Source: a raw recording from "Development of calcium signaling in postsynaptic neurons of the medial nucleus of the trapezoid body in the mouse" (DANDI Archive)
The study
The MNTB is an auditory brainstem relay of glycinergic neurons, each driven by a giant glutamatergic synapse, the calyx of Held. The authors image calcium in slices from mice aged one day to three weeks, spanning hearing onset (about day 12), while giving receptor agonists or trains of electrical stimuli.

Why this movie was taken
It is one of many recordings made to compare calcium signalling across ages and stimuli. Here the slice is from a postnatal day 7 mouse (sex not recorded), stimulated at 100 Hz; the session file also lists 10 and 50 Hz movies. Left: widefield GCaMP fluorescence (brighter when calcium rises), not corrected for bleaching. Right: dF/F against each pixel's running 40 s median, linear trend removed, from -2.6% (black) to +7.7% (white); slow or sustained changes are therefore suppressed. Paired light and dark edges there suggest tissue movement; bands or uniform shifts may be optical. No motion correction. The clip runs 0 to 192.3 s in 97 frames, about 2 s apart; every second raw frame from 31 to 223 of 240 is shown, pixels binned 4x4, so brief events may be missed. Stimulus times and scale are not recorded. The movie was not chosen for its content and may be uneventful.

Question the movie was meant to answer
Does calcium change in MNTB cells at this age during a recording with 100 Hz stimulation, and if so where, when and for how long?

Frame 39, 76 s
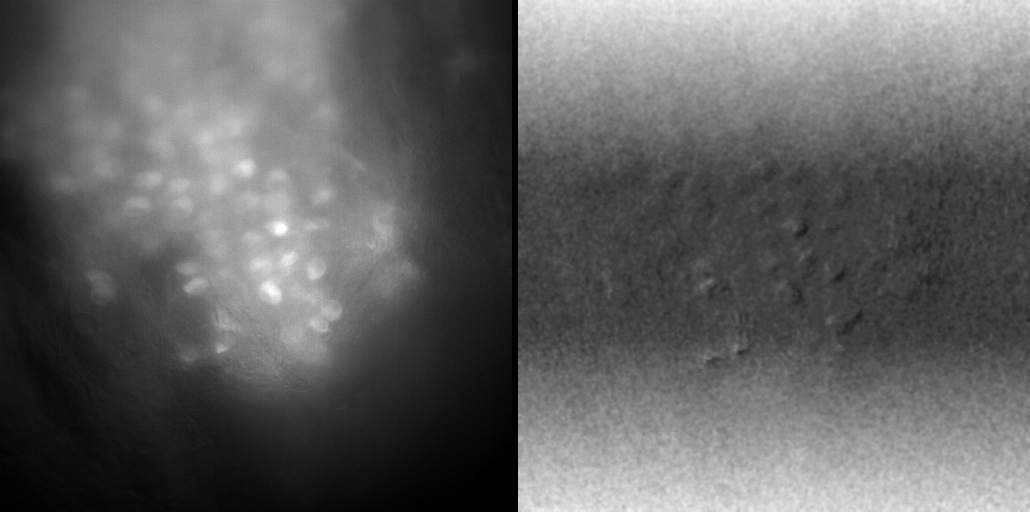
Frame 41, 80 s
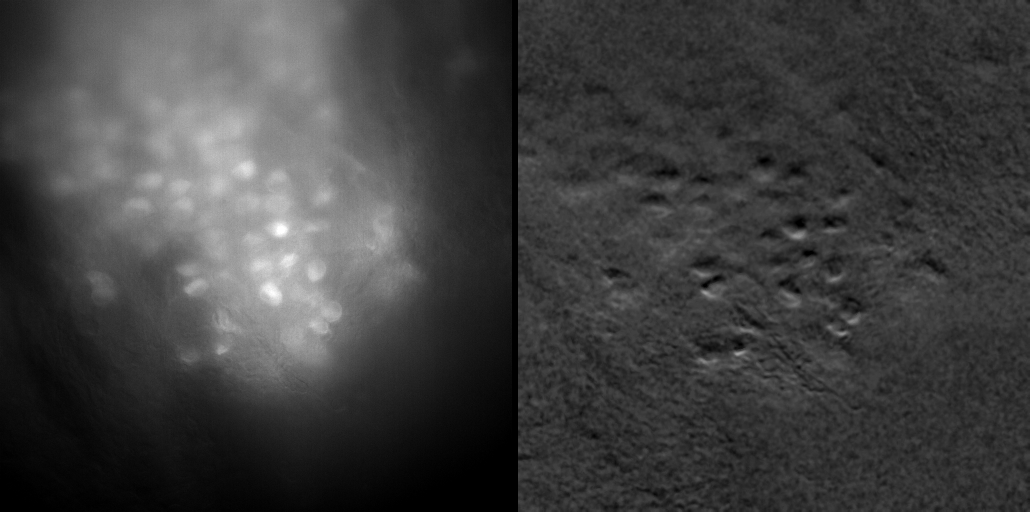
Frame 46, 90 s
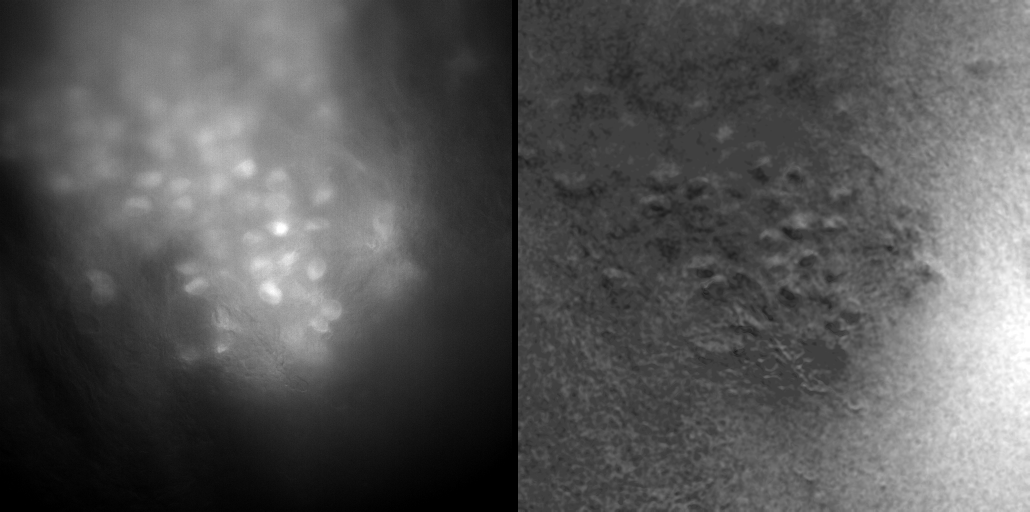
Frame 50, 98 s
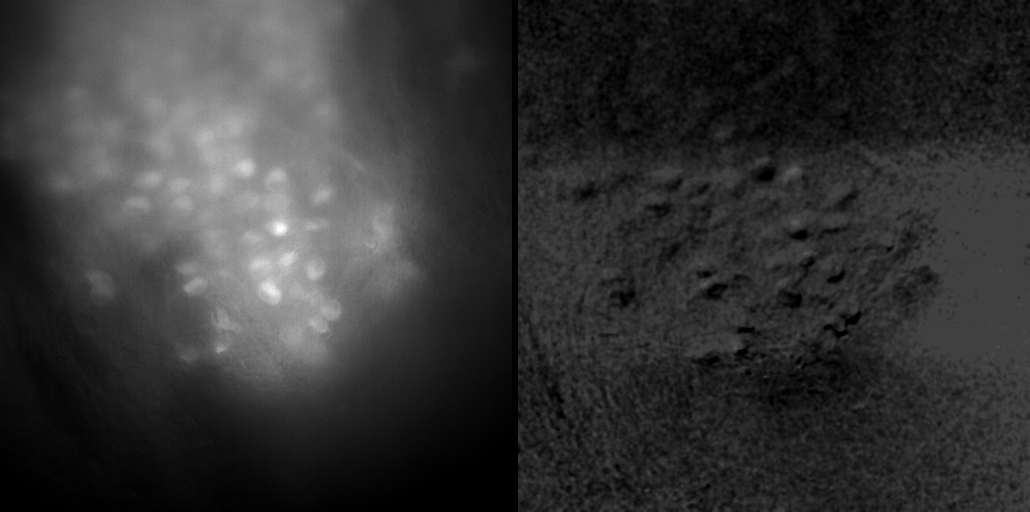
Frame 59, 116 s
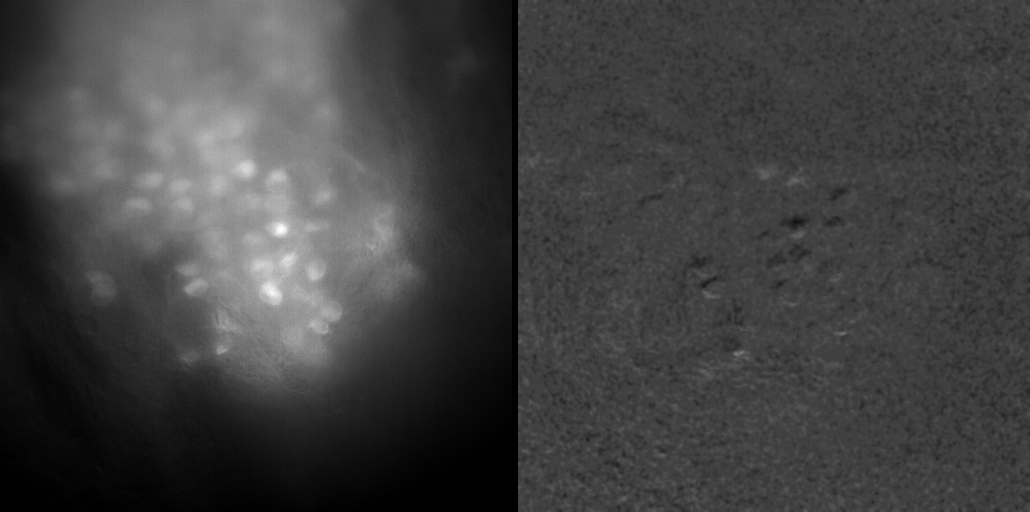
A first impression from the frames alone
A group of mainly deeper cells takes up calcium together, while most sharp somata do not. Seen: faint brightening at 90 s, patchy whole-soma brightening at 92 s, a peak near 94 s, and loss in the deeper cells by about 98 s. Most lower sharp somata show only paired motion edges. Inference: this is probably the response to the 100 Hz train, with only some calyx axons recruited. The split between deep and superficial cells could reflect cut axons or damaged calyces near the slice surface, a spatial limit to axon recruitment, or high resting calcium in sharp cells that leaves GCaMP little room to brighten. Stimulus time is not recorded, so the cause is not proven.

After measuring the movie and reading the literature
Stimulation lights up only one cell group
In one brain slice from a week-old mouse, calcium rose briefly and together in about 14 of 89 cell-like spots, all in one half of the field, probably in answer to a burst of nerve stimulation; why the others stayed silent could not be settled.

Not tested first: there is no stimulus log, no lower-frequency movie of this slice and no depth sectioning, so the cause of the event and of its selectivity is inferred.

MNTB neurons each depend largely on one giant nerve ending, so tract stimulation should make some cells respond and leave neighbours silent. This movie fits that. At 90-94 s, 14 of 89 detected spots brighten together; with a threshold set on separate windows it is 13 of 89, against 1 false positive in 1335 held-out cell-windows. All 14 lie in the upper half: 14/51 against 0/38. Silence below is not simple insensitivity, since added 5% signals were found in 36 of 38 lower spots. Against this, 9 of 89 spots moved down by more than 2% at the same time, so the weakest responders are uncertain, and part of the diffuse brightening is stray light.

Could the processing have made it? The running-median dF/F panel was not used for counting; I used the fluorescence panel. But that panel is 8-bit, binned, shows every second raw frame, and was converted back from display contrast. This limits timing to about 2 s and could hide brief responses; it cannot make a clustered set of round somata brighten. Haze also dilutes percentage changes. Counts depend on the cut-off (4 to 19 of 89 from 4% to 1.5%), although the blurred-cell excess holds at each.

The train is the likely cause: 5 s midline trains were used, and responses in other slices begin near the same point, with 207 about 8 raw frames later. Repetition is thin: 3-4/57 in 207 is clean, 204 has one secure cell, and 164 is by eye only.

Why the rest stay silent is unresolved. Blurred, probably deeper, spots respond more (13/45 against 1/44), also inside the upper half (13/34 against 1/17, p=0.019). Yet lower blurred spots are silent (0/11), and across the field position outlasts focus (partial r -0.45 against -0.02). Depth and fibre recruitment therefore both remain; I lean to recruitment. Resting brightness does not predict response.

The nearest paper I opened is the source itself. It reports 100 Hz calcium responses at P7 and a patch-clamp split between spiking and EPSP-only cells. What is left is a spatial map in one slice. One responder of 89 stays bright for over a minute, a lead only.

Verdict: a real, mostly expected subset response; its selectivity is unexplained.

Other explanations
These rivals can overlap. 
1. Depth or surface damage, about 35% as main reason for the subset. For: blurred 13/45, sharp 1/44; inside the upper half blurred 13/34, sharp 1/17 (p=0.019), and response rises with blur (rho -0.37 with sharpness, p=0.008), while y position there is weaker (rho -0.25, p=0.08). Against: over the whole field, focus with position removed gives partial r -0.02, position with focus removed -0.45; lower blurred spots 0/11. These tests disagree, so depth and position are both live. The strongest responder is only moderately blurred (37th percentile of sharpness).
2. High resting calcium or indicator ceiling, about 10%. Against: resting brightness does not predict response (rho -0.05; +0.06). Resting brightness in widefield includes haze, so this is a weak test.
3. Direct current spread near the electrode, about 10%; electrode position unknown, not testable.
4. Spontaneous network event, about 8%; shared timing with other slices speaks against it.
5. Stray light, movement or focus for all of the somatic signal, under 3%: 13/89 against 1 false positive in 1335 held-out cell-windows. Stray light contributes certainly to the diffuse background, and movement may account for a few weak responders.

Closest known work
Nearest opened: PMC13679670, the source paper. Same preparation, age and 100 Hz train; calcium rises at P7 and, by patch clamp, only a subset of cells spike. What is left as new: only the spatial map in calcium (14/51 upper, 0/38 lower) in one slice. 
PMC13197447 (opened, keyword passages): non-calyceal inputs in gerbil MNTB give facilitating input and a slight plateau depolarisation; no population imaging seen. 
PMC7689866 (not opened, opening lines only): one dominant calyx per cell during development. 
PMC5395213 (not opened, opening lines only): organotypic culture for calyx growth; indirect. 
Recollection that calcium imaging has been used to find MNTB cells with intact inputs (Billups and colleagues) is a lead only; a search did not find it.

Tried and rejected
My earlier claim that position rather than depth explains the subset: narrowed, because inside the upper half blur still matters (p=0.008). My earlier claim that a 5% change would pass in every cell: replaced by an image spike-in, 36/38. My earlier zero false-positive figure: partly circular, replaced by held-out windows. Soma-minus-annulus measure: contaminated by neighbours, e.g. (197,282) reads -56. Gain fit: values down to -0.21 in some sharp cells, read as residual motion or focus error relative to the median, not calcium decreases; this is not proven. Fixed threshold in 164: 0/96 although brightening is visible, so the method misses diffuse responses. Whole-field drop after frame 49 occurs even at the edges, so not read as a biological undershoot. P21 movie: saturated frame and unusable display scale.

